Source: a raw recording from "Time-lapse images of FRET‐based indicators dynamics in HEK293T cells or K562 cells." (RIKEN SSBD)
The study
The dataset tests FRET indicators for binding between cells by clustered protocadherins, adhesion proteins involved in neuronal self-recognition. The collection compares original with optimized linkers and matched with mismatched protocadherin pairs.

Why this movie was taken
It is one of several acceptor-bleaching recordings of the matched, optimized-linker pair. Two separately transfected populations of live human HEK293T cells were mixed and imaged 24 h later: one expresses mouse protocadherin γB2 with the donor mTurquoise2 in EC1, the other γB2 with the acceptor Venus in EC5. Both lack the intracellular domain. Top, cyan: donor (405 nm excitation). Bottom, yellow: acceptor excited directly at 515 nm, not a FRET channel. Both panels show the same 27.6 x 7.2 µm field, one confocal plane (60x, 0.046 µm per displayed pixel), in 60 frames about 1.04 s apart, 0 to 61.3 s. Between frames 10 (9.4 s) and 11 (10.5 s), a full-power 515 nm pulse was aimed at an undrawn 2.8 µm circle, centred about 78% from the left and 35% from the top of each panel. Contrast is fixed per channel, images are lightly smoothed, drift and fading are uncorrected, and the brightest pixels saturate. Temperature is unknown.

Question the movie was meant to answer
Does donor brightness at the contact change when Venus is bleached there, and how do both signals behave inside and outside the targeted spot over the minute?

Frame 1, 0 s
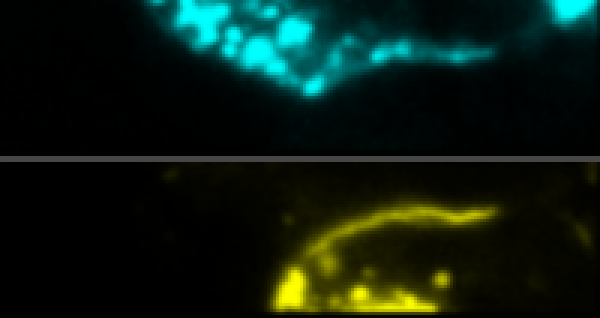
Two HEK293T cells meet here, and each supplies half of an adhesive bond. The upper cell displays γB2 carrying mTurquoise2 in EC1, and the lower one γB2 carrying Venus in EC5. In structural studies, clustered protocadherins bind across cells head to tail, EC1–EC4 against the partner's EC4–EC1, while cis pairing through the membrane-proximal domains helps build larger lattices. That arrangement should bring donor EC1 close to acceptor EC5, allowing energy transfer that dims mTurquoise2. With the intracellular domain missing, the junction reports mainly extracellular binding.

The junction is already formed: Venus makes a nearly continuous curved line, and mTurquoise2 follows much of the same path more patchily, both fading out at about the same end. This matching is what trans-bound γB2 gathered at a contact would produce, but co-localization alone cannot prove binding or FRET. Both cells also hold bright puncta away from the junction, probably γB2 in secretory or endosomal compartments; the brightest are saturated.

The pulse will hit the end of the contact farthest from the donor cell's large cluster of puncta. If Venus is quenching mTurquoise2 there, destroying Venus should brighten the donor locally, and any later Venus return would reveal how mobile the junctional protein is.

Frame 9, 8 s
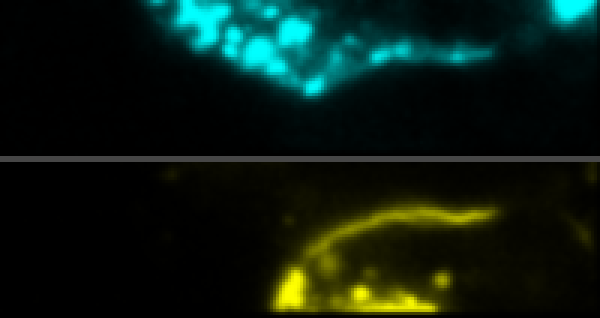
The junction holds steady before the pulse. The γB2 contact keeps its course and both its ends, Venus stays continuous along it, and the brighter mTurquoise2 patches remain at the same sites. Venus has dimmed by roughly a tenth along the contact, which gradual photobleaching from repeated imaging explains more simply than protein loss, because mTurquoise2 does not dim with it and is even a few percent brighter at the far end.

This says the contact as a whole is neither growing nor retracting over 8 s, as expected of an adhesion formed much earlier. It does not show that individual γB2 molecules are fixed: if molecules diffuse in and out at equal rates, the line looks the same, and only bleaching can expose that exchange. The large puncta in both cells also stay put, so they are probably slow or anchored compartments rather than carriers in rapid transit.

With this quiet baseline, an abrupt donor rise confined to the targeted end would be hard to blame on drift or membrane movement.

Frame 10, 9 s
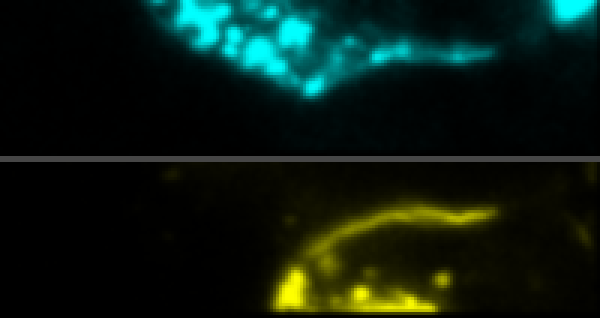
The junction did not visibly change over this last second before the pulse. Venus still runs unbroken to the far end of the γB2 contact, and mTurquoise2 keeps its patches there and along the rest of the line. The small differences in the donor cell's puncta and membrane are no larger than frame-to-frame flicker, so they give no evidence of vesicle delivery or membrane movement.

This is therefore the reference state for the test: donor and acceptor are both present at the targeted end, and neither is rising there. Donor brightness alone cannot yet reveal binding, because a moderate mTurquoise2 signal could mean many partly quenched molecules or fewer unquenched ones. Removing Venus should separate these: only donors that had been transferring energy should brighten, while the untargeted part of the same contact serves as an internal control.

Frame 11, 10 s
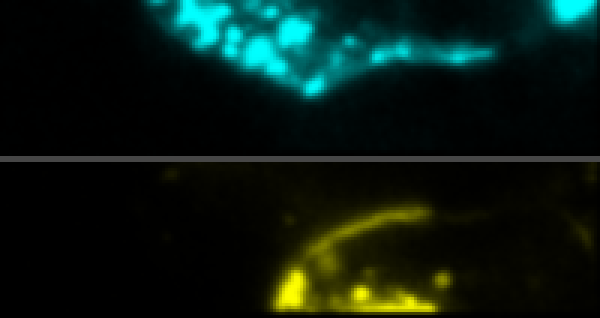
The pulse has destroyed about 94% of Venus fluorescence at the targeted end of the junction, while γB2 itself probably remains in place. mTurquoise2 still follows the membrane along the bleached stretch, so the contact has not retracted. Venus falls off steeply over about a micron and persists along the rest of the line and in the acceptor cell's puncta; the first donor patch outside the spot has also lost about a fifth of its Venus, so it is not a wholly untouched control.

In the bleached stretch mTurquoise2 brightens by about 30%, and along the bleach edge its rise shrinks as the Venus loss shrinks. This is the expected response if trans-bound Venus had been quenching the donor: once Venus stops absorbing, mTurquoise2 keeps that energy and emits it. The step far exceeds flicker, but it must persist to count as unquenching. Bleached YFP can also turn into a cyan-emitting product in some studies, and 500–514 nm light alone raised CFP fluorescence by 10–15% (PMC3072413), so such artefacts could supply part of the rise.

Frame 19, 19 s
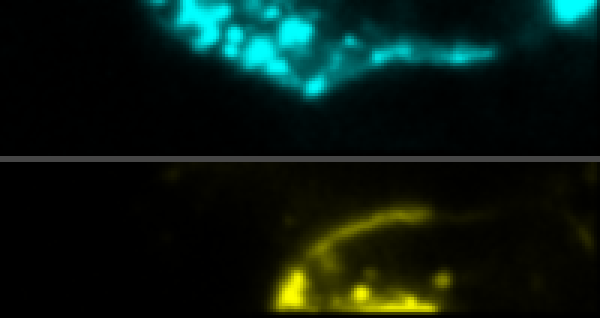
The junctional γB2 is barely exchanging along the contact: nine seconds after the pulse, intact Venus-γB2 has not refilled the bleached end. Venus still stops at nearly the same abrupt edge, and only the faint trace lies beyond it. A freely diffusing membrane protein, at roughly 0.1 µm²/s, would spread more than 1 µm in this time and blur that edge. The γB2 is therefore probably held by trans bonds and cis-linked lattice, although crowding could also slow it, and slower exchange may need longer to show. The unbleached Venus line dims slightly along its length, which fits imaging photobleaching better than flow into the dark end.

mTurquoise2 stays bright along the bleached stretch, so the rise was not single-frame noise. Lasting donor brightness with no acceptor return is what unquenching predicts, since slow exchange would leave donors paired with dead Venus. A stable cyan-emitting Venus product would persist too, so that alternative remains.

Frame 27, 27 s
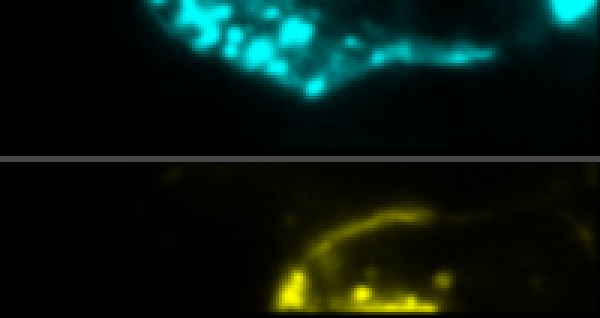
The trans contact stays largely locked: 17 s after the pulse, the bleached end still has no visible refill of intact Venus-γB2, and the bleach edge has neither advanced nor clearly softened. By now free membrane diffusion at the rate used earlier should have spread Venus across much of this roughly 3 µm stretch, so the case for restrained junctional γB2 is stronger. In the acceptor cell, the compartment tucked under the near end of the contact has lost its outline and faded more than the line beside it, so it has probably dispersed or left the focal plane; nothing shows it delivering Venus to the bleached end.

The bleached stretch holds its donor rise of about 30% in full, so there is no sign of renewed quenching. The untargeted mTurquoise2 patches, by contrast, are a few percent weaker and softer than just after the pulse. The remaining Venus line has lost a further 10–20% since the pulse, as cumulative photobleaching would produce. The plateau still fits lasting unquenching, but cannot exclude a stable cyan-emitting product.

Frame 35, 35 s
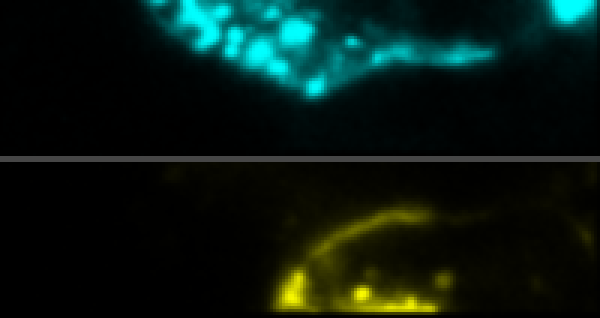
The junction keeps its overall layout. About 25 s after the pulse, intact Venus-γB2 still stops at the same edge, and the faint trace beyond it has not brightened. This extends the case for slow exchange, with one caveat: the acceptor cell's membrane past the bleached end carries little Venus, so nearly all refill would have to come along the contact from the unbleached side.

mTurquoise2 still marks the whole bleached stretch. Its brightest patch there has a slightly lower peak than at 27 s, but the donor summed across the contact stays about 30% above its pre-pulse level, so the protein is spreading or tilting within the focal plane rather than being quenched again or bleached away. Donors freed from energy transfer generally bleach faster because they stay excited longer, yet no such fade appears; it is the untargeted donor patches that weaken. One small donor punctum just behind the contact has brightened and crept about 0.3 µm since the start, without reaching the junction, so at least this compartment is mobile.

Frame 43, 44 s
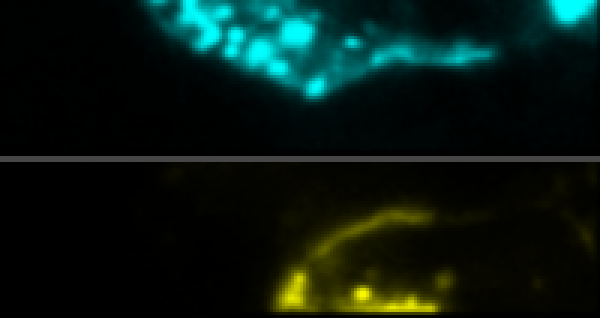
The junction still shows very little exchange: about 34 s after the pulse, intact Venus-γB2 ends at the same place, and the faint trace beyond it has not brightened. The surviving Venus line has lost a quarter to a third of its signal since the pulse, with its shape preserved, as continued photobleaching would produce. Only the acceptor partner is being tested for mobility, because donor γB2 was never bleached in a pattern.

mTurquoise2 in the bleached stretch remains about 30% above its pre-pulse level when summed across the contact. The predicted faster bleaching of unquenched donors is therefore not detected; instead the larger untargeted donor patch has lost over a tenth of its peak. Venus is not patchy at that site, so the donor patch may include vesicles under the membrane that disperse or leave focus.

The compact donor punctum at the near end of the contact stays within about 0.15 µm of its starting place. Venus is not similarly concentrated there, so this is probably a donor-cell compartment beneath the membrane rather than a dense trans-bound cluster.

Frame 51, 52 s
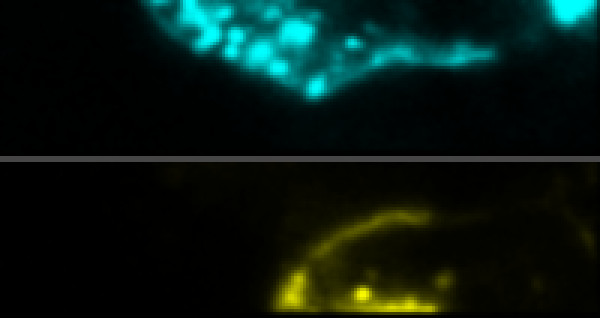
The junction keeps its two-part Venus pattern. About 42 s after the pulse, intact Venus-γB2 still ends at the same place, with no brightening beyond it, while mTurquoise2 continues to the far end of the bleached stretch at about 30% above baseline. The untargeted donor patches have gone on weakening, the larger by about a fifth at its core, and now merge into a more even line. The plateau neither reveals renewed quenching nor settles the cyan-product alternative.

The longer wait tightens the mobility limit. The edge has softened slightly, from about 0.4 to 0.6 µm, which corresponds to roughly 0.002 µm²/s for most labelled acceptor γB2, far below free membrane diffusion. Contact movement or defocus could account for some of that softening, so the true rate may be lower. It does not mean single bonds last this long. Isolated γB2 EC1–5 dimerizes with a dissociation constant near 22 µM (PMC5106212), so individual trans bonds probably break and re-form. Neighbouring cis and trans contacts could hold each molecule in place meanwhile, giving a junction that is stable as a lattice.

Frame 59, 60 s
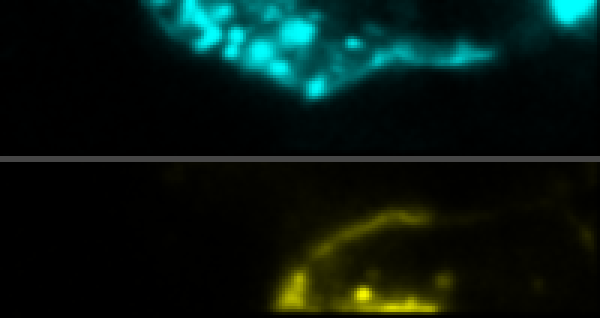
The junction ends the minute much as it settled just after the pulse. About 50 s on, intact Venus-γB2 still stops at the bleach edge, which has softened only slightly, with the faint trace beyond, and mTurquoise2 runs to the far end of the bleached stretch about 30% above its pre-pulse level. The donor patch there is broader with a lower peak, so its signal has spread rather than vanished. Outside, Venus has fallen to about half its starting level, and the untargeted contact has bowed about 0.15 µm toward the acceptor cell.

Taken together, losing Venus raised the donor abruptly and locally, and neither signal reversed. That is best explained by trans-bound γB2 transferring energy within a slowly exchanging contact. A 30% rise would mean an average transfer efficiency of about 23% if all of it is unquenching, an average over paired and unpaired donors that does not measure the fraction bound. Bleaching Venus without any donor, and donor without Venus, would test for cyan artefacts, and a mismatched pair would test whether matching γB2 is required.

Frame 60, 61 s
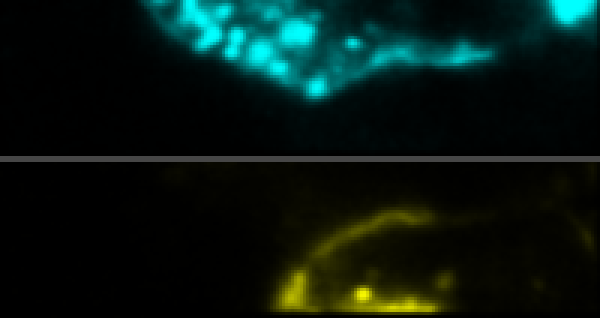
The junction did not visibly change in this last second. Intact Venus-γB2 still stops at the bleach edge, with only the faint trace beyond, and mTurquoise2 still marks the bleached stretch. Slight reshaping of the donor cell's puncta, including the one at the near end of the contact, is no larger than flicker and shows no delivery to the junction.

The record therefore closes with one fast step, visible in the first frame after the pulse, and no visible recovery over about 51 s. Such speed suits a photophysical change, with donors losing their energy acceptor, better than γB2 gathering or rearranging at the contact.

Because both partners lack the intracellular domain, this slow exchange cannot depend on cytoskeletal links made through that domain. The ectodomains' trans and cis contacts probably restrain the protein, although membrane crowding remains possible.

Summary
Two HEK293T cells share an established junction where γB2 on one cell, carrying mTurquoise2, faces γB2 on the other, carrying Venus. Trans binding should bring EC1 near the partner's EC5, so Venus can take energy from mTurquoise2. From 0 to 9 s the contact held its course. By 10 s the pulse had removed about 94% of Venus at the targeted end, while the donor stayed along the membrane and brightened by about 30%. Through 61 s the bleached end did not visibly refill, and the Venus edge softened only from about 0.4 to 0.65 µm. Labelled acceptor γB2 therefore exchanges slowly, at roughly 0.002 µm²/s, probably because trans and cis contacts hold it in a lattice, although crowding could contribute. A related isoform, γB4, forms an ordered array between cells when it lacks its intracellular domain (PMC11830823).

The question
Yes, donor brightness changes when Venus is bleached. Between 9 and 10 s, mTurquoise2 in the spot jumps by about 30%, some ten times the frame-to-frame noise, and summed across the contact it stays there to the end; its patch broadens and loses peak height. Outside, the donor barely steps: 0–5% in the nearest patches, although these lost 13–25% of their Venus to the pulse's margin, and then those patches weaken. Venus inside stays at 5–7% of its starting level. Outside, it falls steadily to about half by 61 s, as cumulative photobleaching would produce.

This fits unquenching of trans-bound donors, with an average transfer efficiency near 23% if all the rise is unquenching. Sister recordings agree: the other optimized-linker contacts rise by roughly 30–45%, two original-linker contacts by about 15–20%, for similar Venus loss. A cyan-emitting Venus product, or light-activated donor (10–15% for CFP in PMC3072413), could supply part of the rise. Specificity for matching γB2 is not tested here.

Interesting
1. Along the bleach edge the donor step follows the local Venus loss: about 8% where 29% of Venus is lost, 13% at half, and 31–38% where most is gone. That favours energy transfer over protein movement, though a light-made cyan product would grade similarly. Repeating the pulse at lower power on contacts with and without donor would separate them.

2. Untargeted donor patches soften and lose up to a fifth of their core brightness within a minute, barely rise when Venus beside them is partly bleached, and have no matching Venus patch. They may include vesicles beneath the membrane that disperse or leave focus, rather than junctional γB2. Confidence is high for the change, low for the cause. Surface-only labelling or TIRF of a flat contact, plus donor FRAP, would test it.

3. The Venus trace in the bleached stretch rises from about 5% to 7% within three seconds, then stays flat. It could be incompletely bleached junctional γB2 plus a small mobile pool or Venus returning from a dark state. Confidence is low. A second pulse and fixed cells would help.

